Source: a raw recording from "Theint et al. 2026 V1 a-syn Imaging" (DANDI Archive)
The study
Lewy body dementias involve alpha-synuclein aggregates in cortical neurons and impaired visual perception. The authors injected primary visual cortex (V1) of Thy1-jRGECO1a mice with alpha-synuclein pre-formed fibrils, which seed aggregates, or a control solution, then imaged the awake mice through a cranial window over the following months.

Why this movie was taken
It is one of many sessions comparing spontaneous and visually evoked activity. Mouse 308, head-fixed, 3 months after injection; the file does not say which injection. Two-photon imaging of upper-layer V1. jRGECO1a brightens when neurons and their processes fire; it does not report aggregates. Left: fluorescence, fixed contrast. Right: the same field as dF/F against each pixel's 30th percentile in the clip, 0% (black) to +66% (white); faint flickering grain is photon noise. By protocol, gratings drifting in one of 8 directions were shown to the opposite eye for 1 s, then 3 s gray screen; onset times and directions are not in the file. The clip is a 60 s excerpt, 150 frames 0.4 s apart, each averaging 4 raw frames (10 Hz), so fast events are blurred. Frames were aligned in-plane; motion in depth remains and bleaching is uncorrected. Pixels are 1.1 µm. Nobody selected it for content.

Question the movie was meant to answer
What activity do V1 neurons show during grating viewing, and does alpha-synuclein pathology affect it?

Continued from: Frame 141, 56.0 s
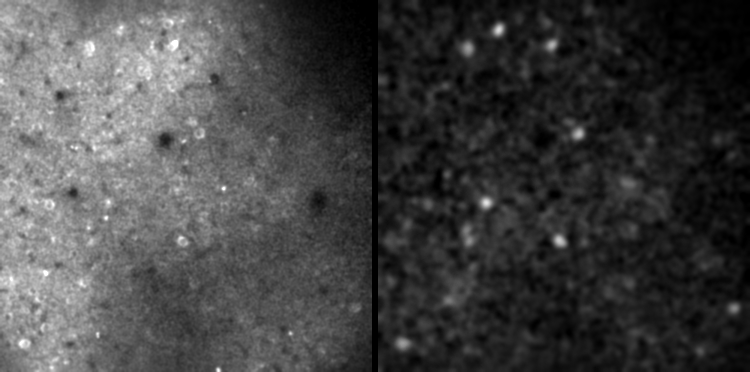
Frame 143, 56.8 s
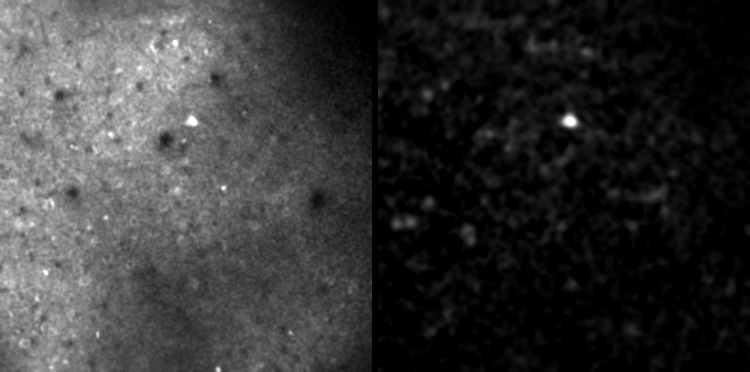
The broad event breaks up within 0.8 s, and upper-layer V1 is left with one strongly firing neuron over quieter neuropil. Most somata recruited at 56.0 s, including the one beside the central vessel, have faded by 56.4 s, while one near the bright upper cluster persists. A close pair on the brighter side strengthens and a soma below the central vessel newly appears; by 56.8 s both signals are weak but visible, a stepwise fall that suits spiking stopping and calcium being cleared.

The pear-shaped soma just above the central vessel, next to the cell active at 56.0 s, then goes from no clear signal to beyond the dF/F ceiling, through a fresh burst. Its shape and position match the neuron that was active at 8.4, 28.4 and 45.2 s. Its resting ring becomes a filled triangle, as bright cytoplasm swamps the dimmer nucleus.

Neuropil sinks from about 10% to 2% above its reference level. Vessels and puncta stay steady, so the quiet and this cell's flare are probably both neural.

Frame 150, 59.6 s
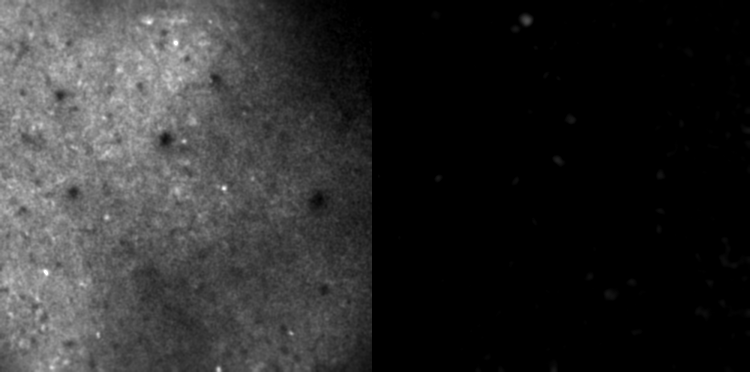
Upper-layer V1 passes brief activity among a few neurons, shows one diffuse rise, and ends the clip nearly silent. The pear-shaped soma above the central vessel falls from beyond the dF/F ceiling to a faint trace by 57.2 s, a drop to about a third in 0.4 s that fits the fast clearance reported in these mice [PMC6181368], so it probably fired one short burst. A ring-shaped cell on the brighter side then rises, followed at 57.6 s by one near the far corner. A neuron below the outer vessel also appears then and strengthens by 58.4 s, probably through continued spiking.

At 58.0-58.4 s neuropil is raised across the brighter half, by up to 15% there, possibly from regionally uneven shared input, but it collapses within 0.4 s and is below its reference level almost everywhere by 59.2 s. Vessels and puncta keep their contrast then, so waning input is the main likely cause, deepened slightly by bleaching, about 6% over the minute. At 59.6 s one soma in the upper cluster is weakly active. Without stimulus, running and injection records, this clip alone cannot reveal a pathological effect.

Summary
In upper-layer V1, spikes admit calcium that brightens jRGECO1a, and clearance then dims it. Somata report firing by individual cells, while neuropil pools signals from dendrites and axons.

Through this minute, small, changing sets of neurons fired in turn: about 100 cells gave roughly 400 transients, 95% of them one to three frames long (0.4-1.2 s). Neuropil rose by about 10-15% at 0.8-2.0, 5.6, 10.4-11.2, 12.0, 17.6, 27.6-28.0, 34.0, 40.4 and 56.0 s, with scattered cells recruited each time, probably reflecting shared drive. Lulls came between, about 8% below the reference level at 33.2 s, 10% at 44.4 s and 13% at 48.0 s, and the clip ended nearly silent. One pear-shaped neuron flared at 8.4 s, stayed active from 9.6 to 13.2 s, and fired again at 28.4, 32.0-32.4, 44.8-45.6 and 56.8 s.

The plane clearly shifted in depth only around 8.0-8.4 and 10.0-13.2 s, when calcium-insensitive puncta lost about a fifth of their contrast; brief dips at 0.8 and 23.6 s may be smaller shifts. In the lulls puncta kept full contrast, so these are probably real falls in neuropil signal, with bleaching (about 6% over the minute) adding a little. Abrupt losses within a frame are no sign of motion: this indicator halves in 0.11-0.18 s in anesthetized Thy1-jRGECO1a mice [PMC6181368].

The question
The movie answers the first half in part and the second half not at all. It shows sparse, brief firing, occasional broader events and one prolonged response. Individual neurons also tend to repeat at the grating cycle: averaged over cells, activity resembles itself after 4, 8, 12 and 16 s. Another mouse's grating session shows the same 4 s rhythm, and a later black-screen session of this mouse does not, so gratings probably drive part of the firing. Examples are the soma by a small vessel (onsets 30.8, 34.4, 42.8, 50.8 s) and one below the central vessel (15.6, 23.6, 27.6 s). Cells differ in their preferred moment in the cycle, and the neuropil as a whole shows no 4 s rhythm, so the broad events cannot be assigned to gratings. Without onset times and directions, onset and offset responses cannot be told apart and tuning cannot be measured.

Whether alpha-synuclein pathology affects firing cannot be judged: the injection is unknown here and in the other sessions, and aggregates are invisible. Neither the prolonged firing nor the lulls should be read as pathological.

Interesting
1. The pear-shaped neuron fired for nearly 4 s once (9.6-13.2 s), but for only 0.4-1.2 s in its later bouts. It could have state-dependent excitability or stronger recurrent input. I am sure of the activity, less of its duration, because the plane was displaced then and the fluorescence was at the display ceiling. Cell-attached recording during imaging, or trial-aligned repeats, would test it.

2. Neurons follow the 4 s cycle at different phases, yet the neuropil does not follow it. In other awake mice, neuropil responded to gratings more reliably than somata [PMC5519560]. Arousal swings may mask a small visual signal here, which is a guess. Aligning both to grating onsets, with running and pupil records, would separate them.

3. Very bright puncta persisted from 0.0 to 59.6 s without matching transients. jRGECO1a accumulates in lysosomes, including in Thy1 mice [PMC4846379, PMC6181368], and lipofuscin is an alternative; identity is uncertain here. Spectral imaging and LAMP1 staining would distinguish these, and phospho-synuclein co-staining would show any relation to aggregates.

